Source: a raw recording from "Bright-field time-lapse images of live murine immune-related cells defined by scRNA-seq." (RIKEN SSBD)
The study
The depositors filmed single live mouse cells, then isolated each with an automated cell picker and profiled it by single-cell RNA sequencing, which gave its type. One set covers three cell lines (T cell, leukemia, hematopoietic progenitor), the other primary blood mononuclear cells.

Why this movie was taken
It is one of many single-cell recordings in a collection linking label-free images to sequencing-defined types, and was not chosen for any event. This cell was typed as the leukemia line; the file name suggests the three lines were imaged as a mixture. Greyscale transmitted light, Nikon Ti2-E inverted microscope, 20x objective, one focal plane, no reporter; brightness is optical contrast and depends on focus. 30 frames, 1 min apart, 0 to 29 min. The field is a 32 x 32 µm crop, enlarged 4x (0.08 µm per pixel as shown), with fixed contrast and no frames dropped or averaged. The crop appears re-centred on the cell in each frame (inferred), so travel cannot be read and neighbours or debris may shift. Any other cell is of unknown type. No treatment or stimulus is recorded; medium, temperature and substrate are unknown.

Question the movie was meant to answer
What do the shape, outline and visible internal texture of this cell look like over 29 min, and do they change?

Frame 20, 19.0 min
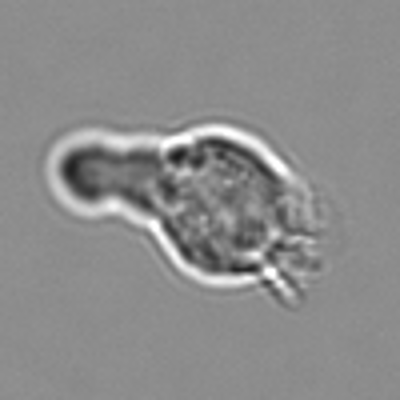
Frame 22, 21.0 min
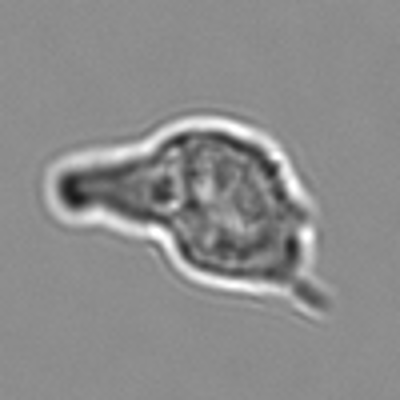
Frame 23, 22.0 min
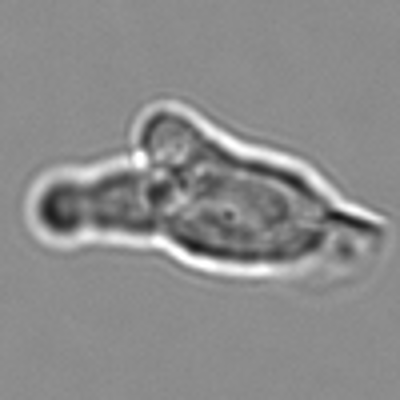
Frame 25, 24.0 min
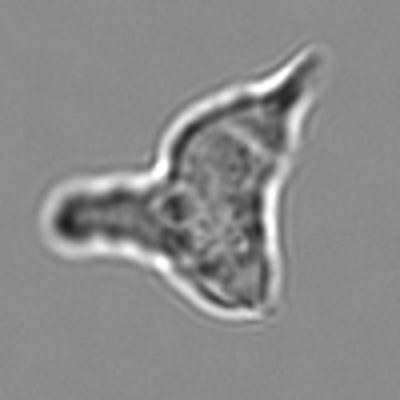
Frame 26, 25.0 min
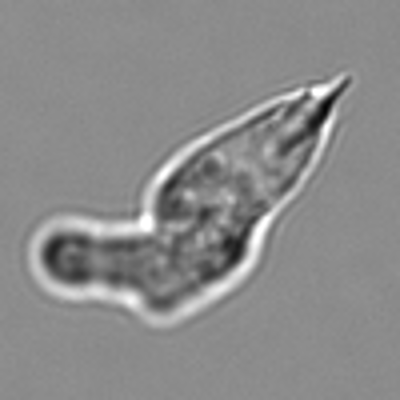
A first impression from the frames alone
One rod-like front fold appears to sweep around the cell edge for about 7 min, rather than several fronts forming and failing. Seen in frames: the thick finger (19 min), corner stub (21 min), straight dark edge (22 min), thick fold (23 min) and creased horn (24-26 min) look alike: narrow, dark and straight. Read by eye from the body centre, they turn mostly one way through roughly 110 degrees. The structure is gone at 27 min, and a new bent tip at 28 min lies back near the tail's axis. A shorter turn of the dominant front in the same sense is visible from 12 to 16 min, followed by a similar reset at 17 min. The earlier notes treat these as separate protrusions or steering choices. Established knowledge: actin waves can travel sideways along the edge of motile cells. Inference: one persistent lamellipodial fold, or the active zone beneath it, may travel around the front until it is far off the tail's axis, collapse, and restart. That would make the apparent competition between fronts partly a rotating protrusion zone. The 0-8 min frames do not follow the pattern cleanly, and no distinct rod is seen at 20 min.

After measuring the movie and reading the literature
Cell's front drifts sideways; one rod unproven
In one leukaemia cell the leading end shifted from one side to the other over about seven minutes, but pictures taken a minute apart cannot show one fold travelling round it, and short-lived fronts replacing one another explain the frames at least as well.

A crawling white blood cell steers by pushing out thin sheets at its front while dragging a narrow tail. The first reader proposed that what looks like several fronts competing in this leukaemia cell is one fold that travels round the edge for seven minutes, collapses and restarts. The deciding test, imaging every few seconds with an actin marker, cannot be run on these minute-spaced pictures.

The drift is partly there, in one cell and one episode. From 19 to 26 min the farthest part of the front moves 120 degrees across the image. The tail turns 37 degrees the same way, leaving 50-87 degrees relative to the tail, depending on threshold and centre. Five of seven steps go forward, whether by the tip or by the whole protrusion profile. At 27 min the rod is gone; at 28 min a new tip lies on the other side of the axis. In the image the order exceeds shuffled frames (p = 0.0125-0.03 with window choice allowed for). Relative to the tail it is weaker (p = 0.05 and 0.12) and compatible with ordinary front persistence (p = 0.14-0.41). The earlier turn at 12-16 min is not significant (p = 0.23 relative to the tail).

The single rod is not shown. At 20 min several blobs span the front and there is no rod. The shapes before and after differ: a bright-cored finger, a corner stub, a sheet edge, a thick fold, a creased horn. Two opposed fronts coexist at 13 min and again at 24 min, the second in the middle of the supposed sweep. Those two moments look like competition.

None of three further leukaemia cells shows a rod sweep, although the drift scan was too weak to catch a planted one. The longest one-way run, 153 degrees, is in a rodless progenitor cell, so ordered angles do not identify a travelling fold.

Published work offers an ordinary account. In HL-60 cells the sheets last about 60 seconds and most collapse into linear remnants (PMC5614560). If this line behaves alike, which is inference, consecutive frames usually show different sheets. Amoeboid cells often make a new front by splitting the last, and protrusive activity can also shift along the edge. The record reports none of this for the cell, and no paper was found.

I favour successive short-lived sheets plus turning of the cell axis (about 70%). A sideways-moving active zone remains possible (about 20%); one persistent rod is unlikely (about 5%).

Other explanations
1. A sideways-moving active zone that renews its sheet (about 20%). For: net tail-relative drift of 50-87 deg; shifted profiles overlap better than unshifted ones in frames 22-25 (0.96, 0.96, 0.85 against 0.88, 0.73, 0.44); protrusive activity moves along edges in other cells. Against: best shift always overlaps at least as well by construction; frame 25 splits; no clear repeat in frames 13-17; tail-relative AR(1) p 0.14-0.41. Not separable from the best explanation at 1-min sampling.
2. One persistent rod sweeping for 7 min (about 5%). For: similar dark straight look in several frames. Against: absent at 20 min, changing form, T-shape at 24 min, sheet life about 1 min in HL-60.
3. Cell-axis rotation or steering alone (about 4%). For: tail turns 37 deg. Against: 50-87 deg remains relative to the tail.
4. Imaging artefact (about 1%). Re-centring is translation and cannot make an angular drift; there was no averaging or projection; background SD is 1.1-1.45 in frames 20-27. Focus can change a fold's bright/dark look, and one focal plane with 1-min sampling can make different sheets look like one moving rod: this affects identity, not net drift.

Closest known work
NEAREST, PMC5614560 (opened): HL-60 pseudopods are thin free-standing sheets and rosettes, last ~60 s, mostly collapse into linear filopodium-like structures, and are associated with turning. Same: likely forms and turning. Differs: human line, lattice light-sheet, no multi-minute sweep in the passages read.
PMC2668753 (opened): Dictyostelium pseudopods split at ~55 deg from the last, ~10% as Y-splits with one retracting; alternating steps ~3 times commoner than same-side ones. Same: split-and-choose. Differs: organism; our drift is mostly one way.
PMC3305346 (opened): curvature and protrusive activity travel along the Dictyostelium boundary (~35 um/min without surface contact). Same: moving active zone. Differs: organism, seconds sampling, much faster.
PMC3914813 (opened): model paper citing lateral waves and bulges travelling along lamellipodia. No leukaemia cell.
PMC7725310 (opened): neutrophil pseudopod growth time ~5 s; many could form between our frames.
PMC9033267 (opened): HL-60 leading-edge stability; no sweep in passages read.
PMC12088397 (abstract only): pseudopods compete for actin until one wins.
PMC6799977 (abstract only): travelling-wave model of migration modes.
Left as new: at most one unmarked example in a mouse leukaemia line of a slow, minutes-long front drift and reset, with continuity untested.

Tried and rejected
Single-threshold or centre effect: not the cause of the net drift, which survives 12 variants. Crop re-centring: cannot make angular drift. In-window p values alone were not accepted, because the window was chosen after seeing it. Longest-run tests in this movie were not unusual where printed (p 0.24-0.89; output cut before the last variant). Circular drift scan and profile-shift test added; the scan missed a planted synthetic sweep (p = 0.16), so its null results are not evidence of absence. Searches for 'circus movement' and lateral leukocyte waves gave no multi-minute rod sweep in leukaemia cells.

